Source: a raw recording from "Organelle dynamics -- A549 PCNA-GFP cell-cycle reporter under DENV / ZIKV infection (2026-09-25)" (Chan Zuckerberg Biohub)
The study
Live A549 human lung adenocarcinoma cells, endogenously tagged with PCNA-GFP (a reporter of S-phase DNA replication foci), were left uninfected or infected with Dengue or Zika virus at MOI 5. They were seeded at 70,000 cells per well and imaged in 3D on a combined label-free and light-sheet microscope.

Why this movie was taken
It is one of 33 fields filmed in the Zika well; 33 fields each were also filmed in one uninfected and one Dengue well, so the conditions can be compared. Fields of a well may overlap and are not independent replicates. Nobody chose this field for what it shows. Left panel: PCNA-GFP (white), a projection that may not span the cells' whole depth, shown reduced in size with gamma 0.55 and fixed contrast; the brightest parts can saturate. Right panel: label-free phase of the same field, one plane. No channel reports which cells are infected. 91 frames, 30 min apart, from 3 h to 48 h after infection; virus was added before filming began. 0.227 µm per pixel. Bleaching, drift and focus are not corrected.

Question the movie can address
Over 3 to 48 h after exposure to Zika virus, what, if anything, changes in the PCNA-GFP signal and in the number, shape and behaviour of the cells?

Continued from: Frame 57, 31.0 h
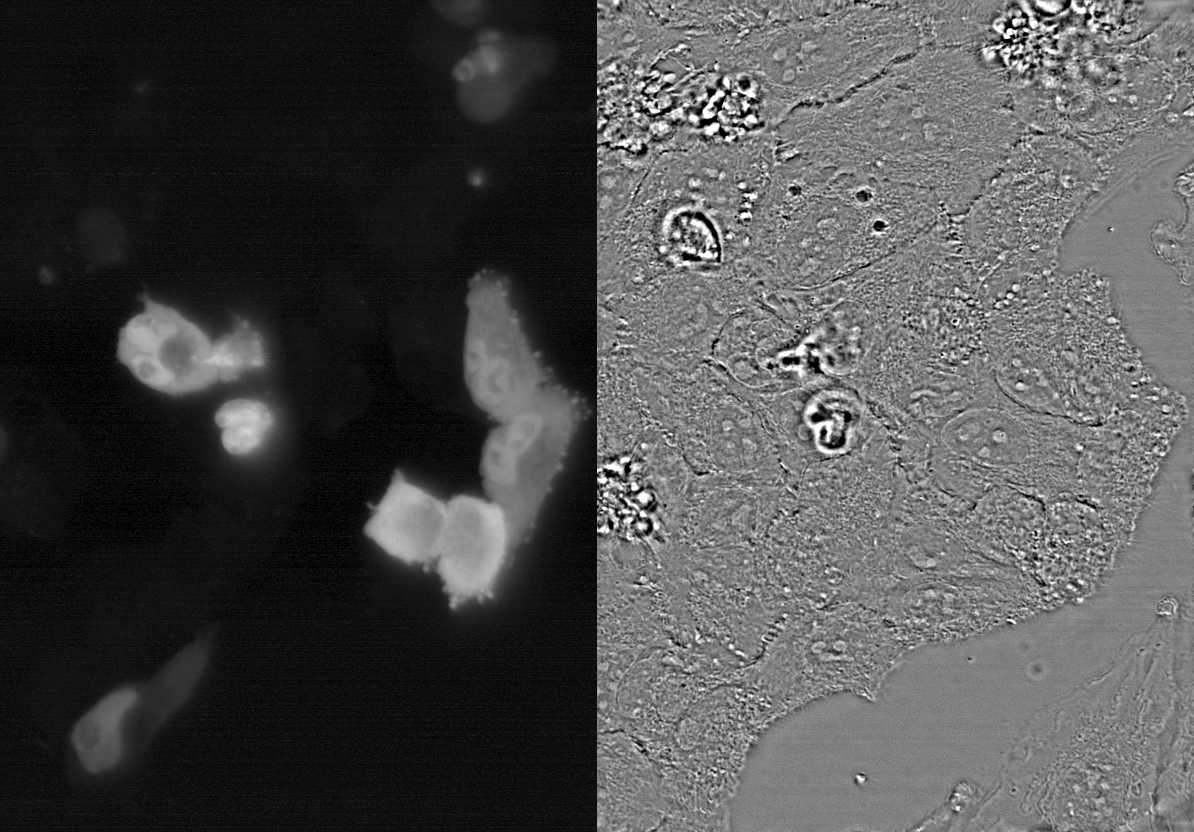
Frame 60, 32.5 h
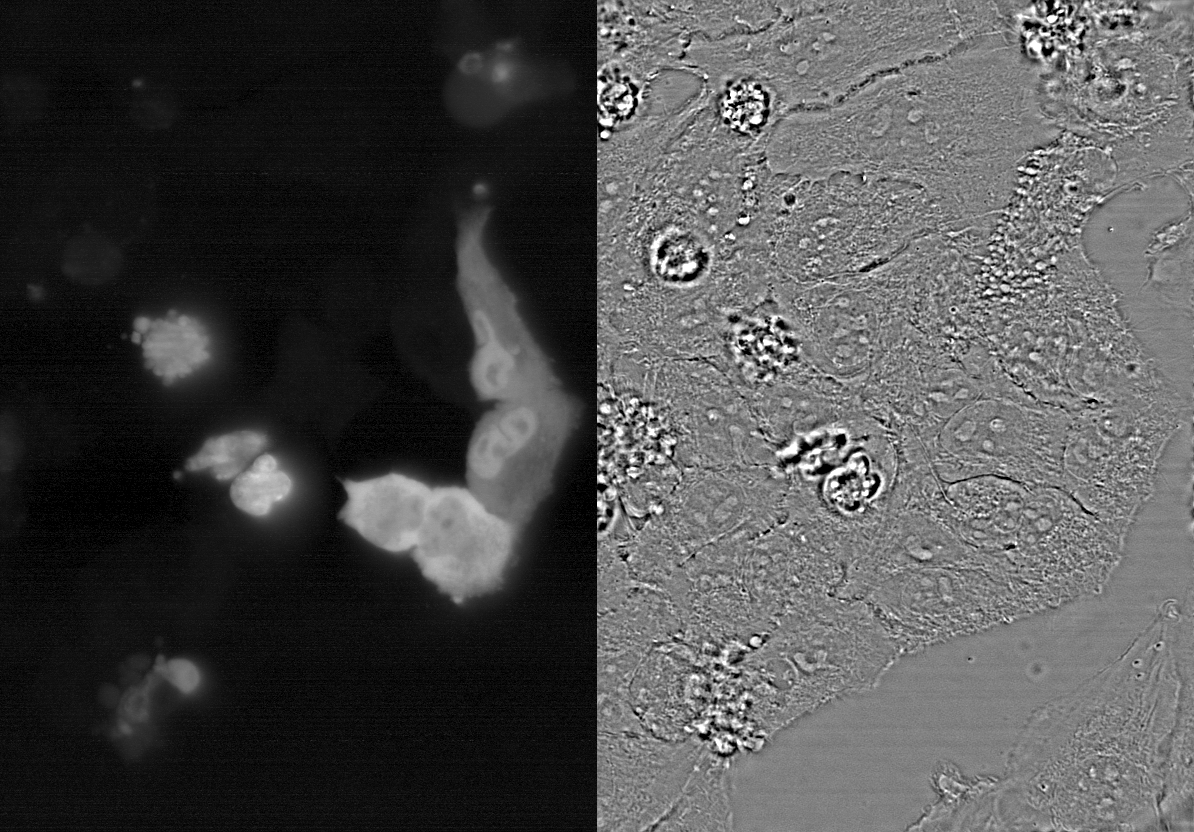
Two PCNA-bright cells die abruptly while the edge daughters rebuild their nuclei. The interior cell, probably the remaining daughter whose fate was unclear, is still spread at 31 h with large PCNA-poor spaces; by 31.5 h it is a cluster of blebs, and by 32.5 h a compact ball. The lower-corner cell's nucleus, kidney-shaped for some 10 h around a PCNA-poor perinuclear area and narrower since 27 h, buds at one end at 31.5 h; between 32 and 32.5 h its PCNA breaks into dim bodies and one compact mass, and its body turns granular. Such fast fragmentation again fits apoptosis. In infected A549 cells Zika replication vesicles cluster on one side of the nucleus (PMC13288479), so a viral compartment could have dented this nucleus, but that is a guess: no marker shows it.

At the edge, the upper daughters now concentrate PCNA in nuclei that exclude it from nucleoli, and one stretches along the margin. The lower pair shows nucleoli emerging, but its nuclei remain slightly dimmer than the cytoplasm two hours after division, so PCNA import is slower or thick cytoplasm masks it. A neighbouring PCNA-dim cell fills with round granules, perhaps vacuoles or blebs.

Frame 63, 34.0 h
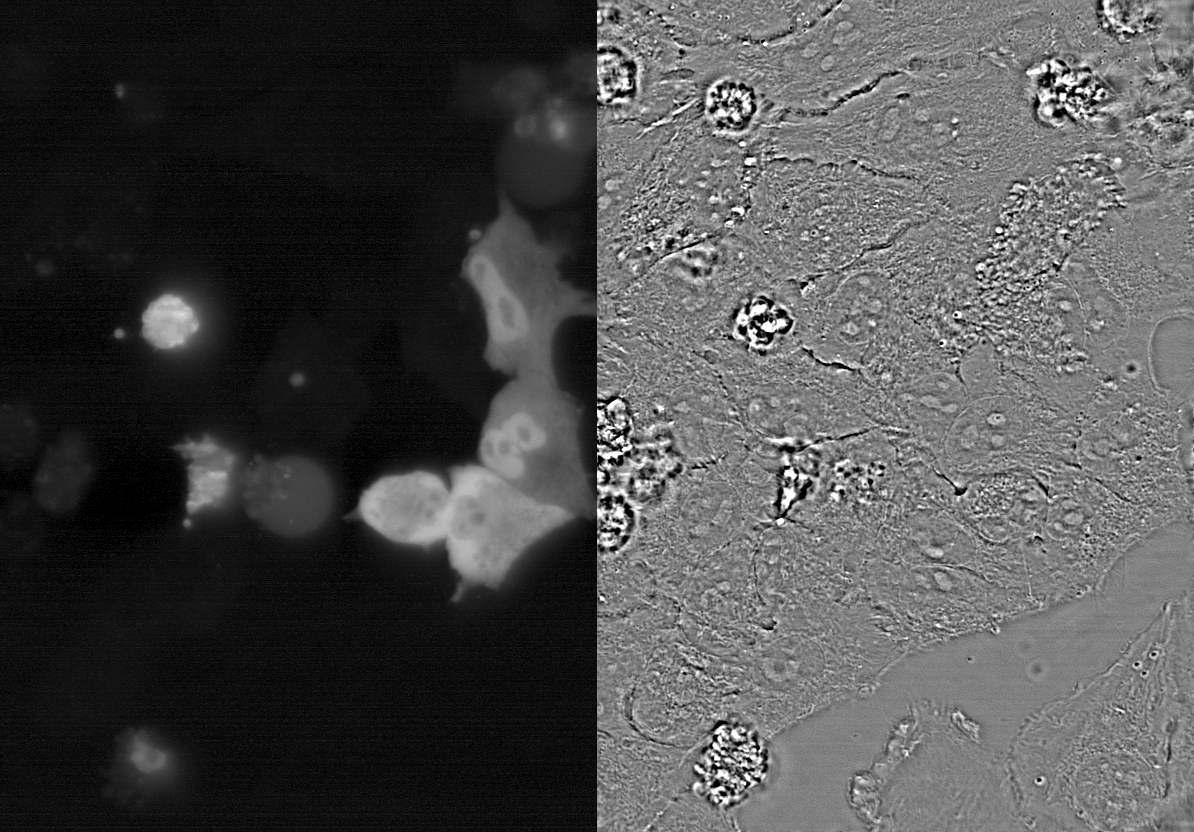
Dead cells now pass from apoptotic shrinkage to what is probably secondary necrosis, as no neighbour has visibly cleared them. The two-lobed PCNA-bright remnant in the interior is compact at 33 h. By 33.5 h it is a large, smooth, dim balloon beside coarse granules, and it barely changes afterwards. A membrane that fails, admits water and leaks or dilutes PCNA-GFP would explain this. A similar dim sphere enlarges near the upper margin. The recently blebbed interior cell is instead still condensing, its signal concentrating into a smaller, brighter ball, while the lower-corner cell draws its fragments into a granular ball around a small PCNA-positive core.

The edge daughters survive. The upper two spread, with nuclear PCNA diffuse around large nucleoli, consistent with G1. In the lower pair, nuclear PCNA is still no brighter than cytoplasmic after 3.5 h, so import may be slow. The granule-filled cell has stayed granular, which argues against transient division blebs. Living cells still extend into the open gaps.

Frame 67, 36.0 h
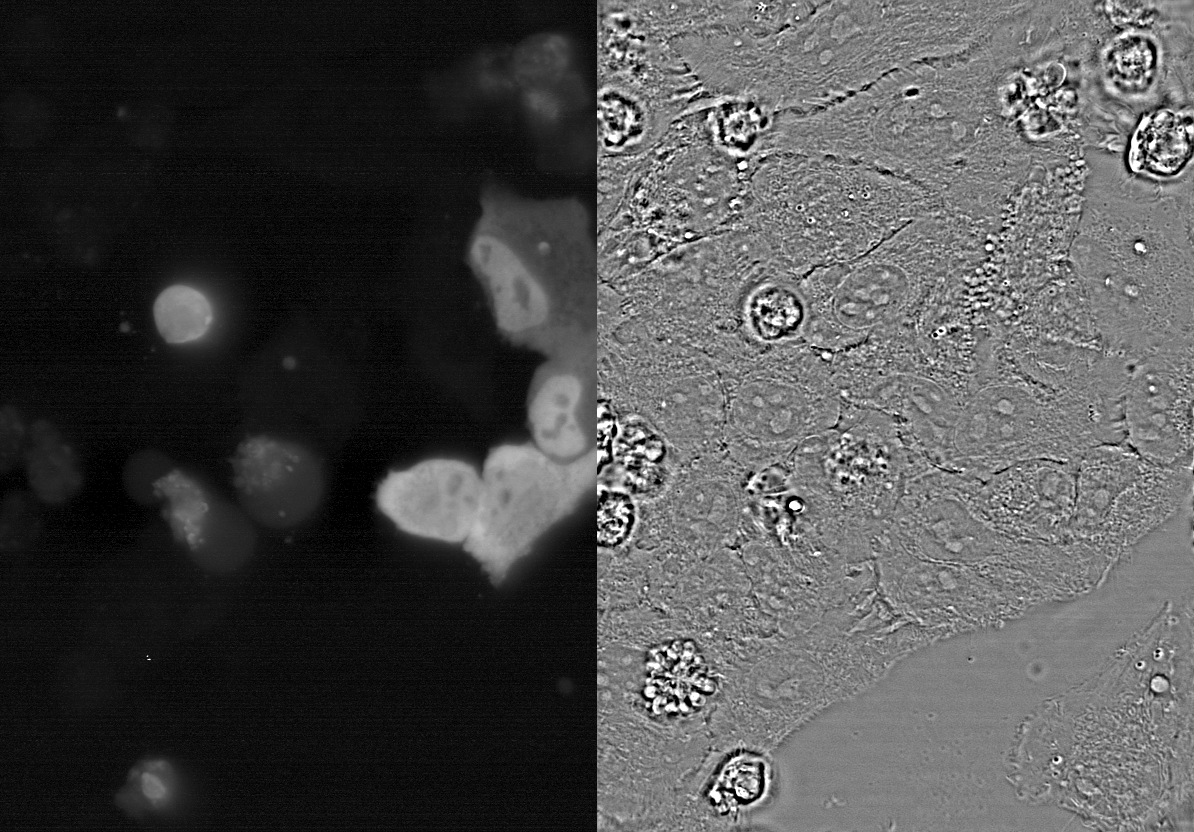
Secondary necrosis spreads among the corpses. The angular PCNA-bright remnant in the island's interior holds its shape to 34.5 h, then dims abruptly by 35 h; smooth, faint balloons flank its granular core by 36 h. This repeats its neighbour's course and strengthens the idea that failing membranes let water in and PCNA-GFP out. The recently blebbed interior ball becomes smooth and, after condensing to its brightest at 34 h, has lost about a quarter of its signal by 36 h without swelling, so leakage may be starting.

A PCNA-dim cell near the lower edge turns into a cluster of bubbles by 35.5 h and tightens by 36 h, favouring death over cytokinesis. A ruffling lamella that had reached into the gap withdraws between 34.5 and 35.5 h; a PCNA-positive corpse seen there only at 35 h probably drifted through.

The upper edge daughters remain in apparent G1, without foci. The lower pair still shows no nuclear enrichment about 5.5 h after division, so simple delay is less convincing: impaired import, leaky nuclear envelopes or masking by thick cytoplasm remain possible.

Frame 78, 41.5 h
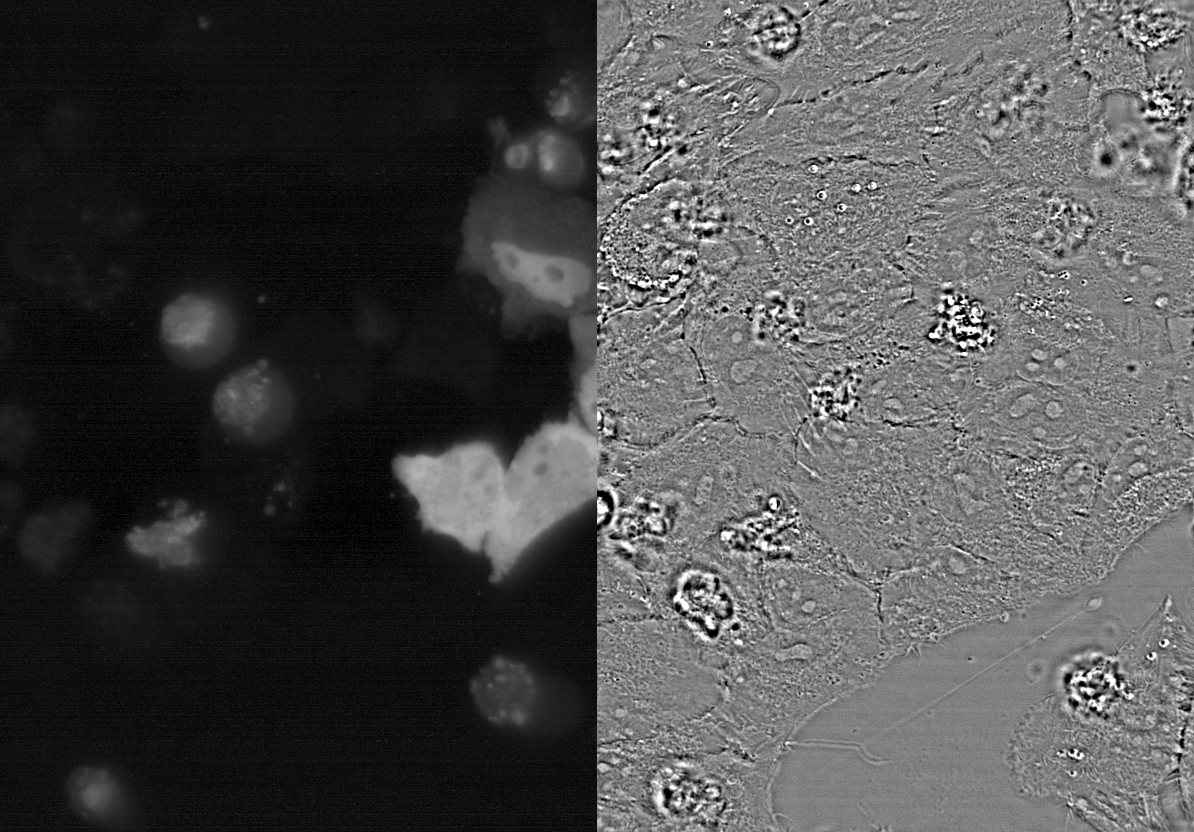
Secondary necrosis reaches the recently blebbed interior cell. It swells by 37 h, its PCNA signal falls to little more than half its 36 h value by 37.5–38 h, and it becomes a granular, PCNA-positive core inside a dim balloon, about 6 h after blebbing; this fits a membrane that began to fail near 36 h.

Two PCNA-dim cells near the upper edge also die. The granule-filled one blebs at 37 h, retracts on thin fibres by 38 h, rounds up and is a coarse granular body by 41.5 h, so its long granular phase probably preceded death. A vacuolated neighbour contracts from 38 h and fragments by 40 h.

Two other PCNA-dim cells round on retraction fibres, one at 38.5 h and one at 39.5 h, and each has flattened by the next frame, probably divisions, so the cycle may still be turning.

The edge daughters show no replication foci about 11 h after division, fitting a long G1 or arrest. The lower pair's nuclear PCNA still merely matches its cytoplasm despite visible nucleoli, making simple import delay unlikely. Zika relocates an import factor, karyopherin α6, to the perinuclear region (PMC13288816), but a viral role here is a guess.

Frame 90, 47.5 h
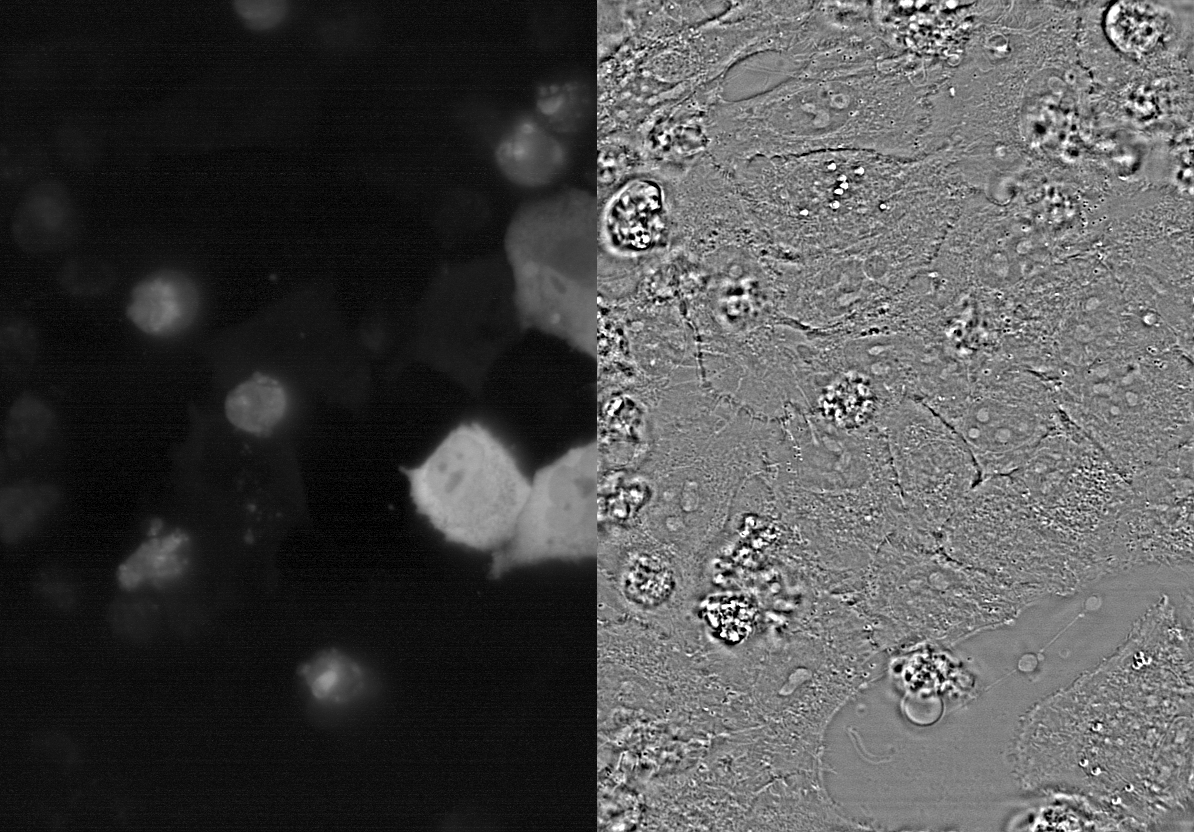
The edge lineage stays out of S phase while the corpses change and living neighbours still spread and divide. A PCNA-dim cell between the edge daughters contracts around a chromosome plate at 44 h, held by retraction fibres; its place is granular at 44.5 h and flat cells with rebuilt nucleoli occupy it by 45.5 h. Mitosis therefore continues among PCNA-dim cells.

The lower edge daughters still show no PCNA foci about 17 h after division, long enough to favour G1 arrest, although a slow G1 is possible. Their nuclear PCNA still matches or falls slightly below the cytoplasm. One withdraws its pointed protrusions and becomes more compact by 47.5 h, but it neither blebs nor rounds. In the upper edge cell nuclear enrichment also looks weaker, though it lies partly outside the field.

One interior corpse loses its dim balloon between 42.5 and 45.5 h, leaving a compact core, probably because the swollen membrane collapsed. Granules nearby sit within a faintly fluorescent flat cell, raising the possibility of limited debris uptake. New granular bodies among PCNA-dim cells suggest further deaths, though some corpses drift. The sheet still advances into the gap.

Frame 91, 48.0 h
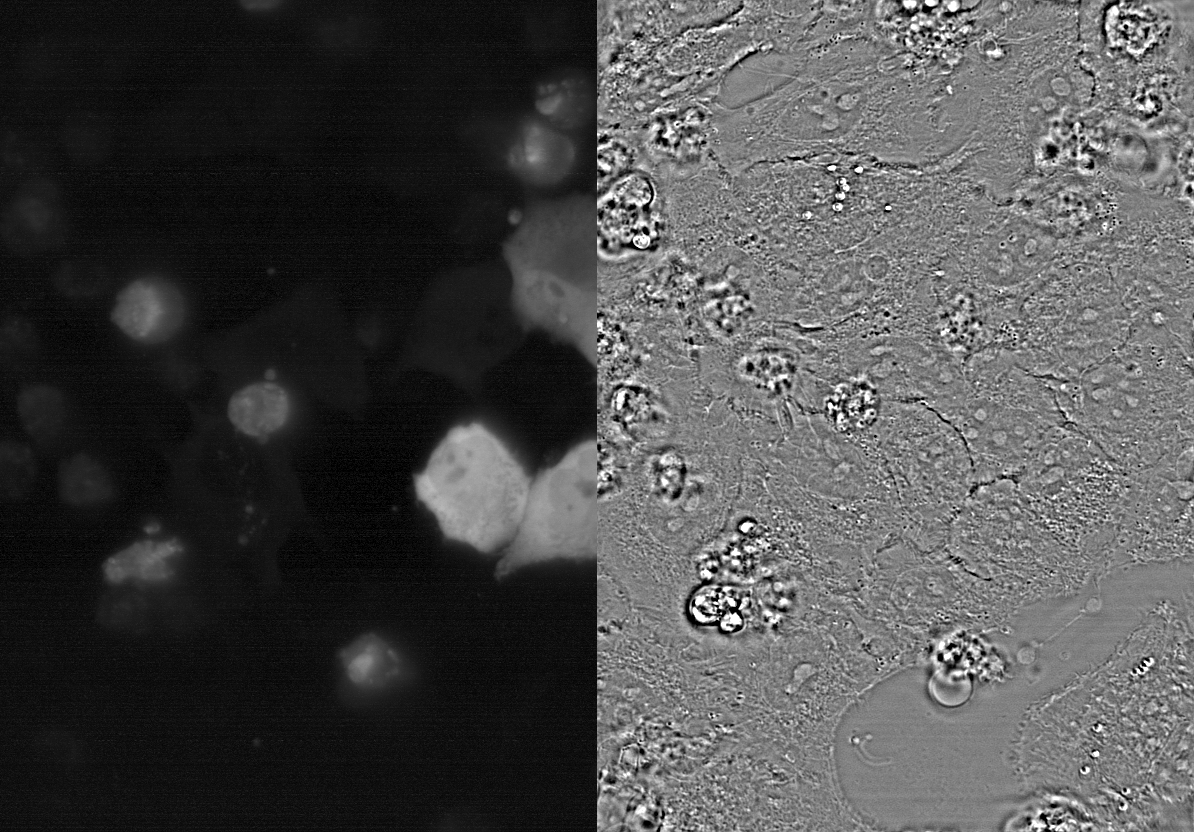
Corpses shed fragments while the living sheet stays intact. A small PCNA-positive bud on the interior ball has separated from its surface by 48 h, and a piece beside the elongated corpse also stands further away, so dead cells are still breaking up. Several corpses shift between neighbours, so a granular body newly visible in the interior may have drifted in rather than just died. The granules over the faint flat cell stay within its outline, which mildly favours uptake, although sticking to its surface would look the same.

The lower edge daughters still lack replication foci about 17.5 h after division, and the compact one has drawn its last point in further without blebbing. The sheet's rim barely moves in this half hour, but the open gap has shrunk from about a third of the field at 3 h to about a twentieth.

Over the whole film, PCNA-bright cells replicated and divided until 30.5 h, then mostly died or stayed out of S phase, while PCNA-dim neighbours filled space and some divided as late as 44 h. Uninfected fields filmed the same way keep replication foci beyond 45 h and gather far fewer corpses, so a delayed Zika cytopathic effect is the likelier reading, though each condition is a single well.

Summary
A549 cells copy their DNA with PCNA clamped at replication sites, so PCNA-GFP forms foci in S phase and is diffuse at other times. At 3 h the island was flat and healthy, with two upper-margin nuclei replicating. One interior cell entered S phase by 8.5 h, finished by 19.5 h and divided by 20.5 h; its probable sister died at 16.5–17 h. Two edge cells showed foci from 14 and 15.5 h, lost them by 27.5 and 28 h and divided separately by 30–30.5 h. PCNA-dim cells divided throughout, from 4 h to about 44 h.

Death spread from about 24 h and took both daughters of the interior cell, the second at 31.5 h, and the lower-corner cell at 32.5 h. From 33.5 h several corpses ballooned and dimmed, probably secondary necrosis, and debris accumulated with little clear removal. The lower edge daughters showed no new replication foci for about 17.5 h and never regained clear nuclear PCNA enrichment. Living cells still spread, closing the gap from about a third of the field to about a twentieth.

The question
The movie answers partly. Replication foci are prominent from 3 to 27.5 h but absent at 31, 36 and 48 h, when PCNA lies in diffuse nuclei, whole cells or corpses. Granular and rounded corpses increase strikingly between 17.5 and 48 h, although some drift in and total cell number was not counted. Living cells remain flat and some still divide. Three uninfected fields filmed the same way behave differently: replication foci are still present at 45.5 h, and coarse granular texture covers 2–5% of the field at 36 h, against 12% here and 7–10% in two other Zika fields, which also lose nearly all foci by 42.5 h. This favours a Zika effect over phototoxicity or crowding, and A549 cells are reported to undergo apoptosis 48 h after high-dose Zika infection (PMC7349056). Each condition is one well, fields of a well are not independent, and no channel marks infection, so the assignment is probable, not proven.

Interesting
1. The lower edge daughters lack clear nuclear PCNA enrichment from 31 to 48 h, and the interior daughters born at 20.5 h lacked it before dying, while the upper edge daughters regained it by 32.5 h and a pair of uninfected daughters within about 3 h of division. This could mean impaired import, a leaky envelope or thick overlying cytoplasm. The pattern is fairly sure, the cause is not. Full-depth 3D ratios, an NLS reporter and viral-antigen staining would test it.

2. The upper-margin nucleus held PCNA foci for at least 20 h and then died by 24 h, whereas S phase took about 11 h in the interior cell, 12–14 h in the edge cells and 10.5–13.5 h in one uninfected cell. Replication stress or DNA repair is possible; confidence is moderate, from one cell. EdU pulses with γH2AX and RPA staining, compared across wells, would distinguish them.

3. Most early PCNA-bright lineages died, but PCNA-dim cells died too. In uninfected fields PCNA-bright cells survive and divide under the same imaging, so light alone is an unlikely cause; high PCNA-GFP might still mark cells vulnerable to infection, though bright deaths are easier to notice. Confidence is low. Tracking survival against starting brightness, with infection stained afterwards, would test this.

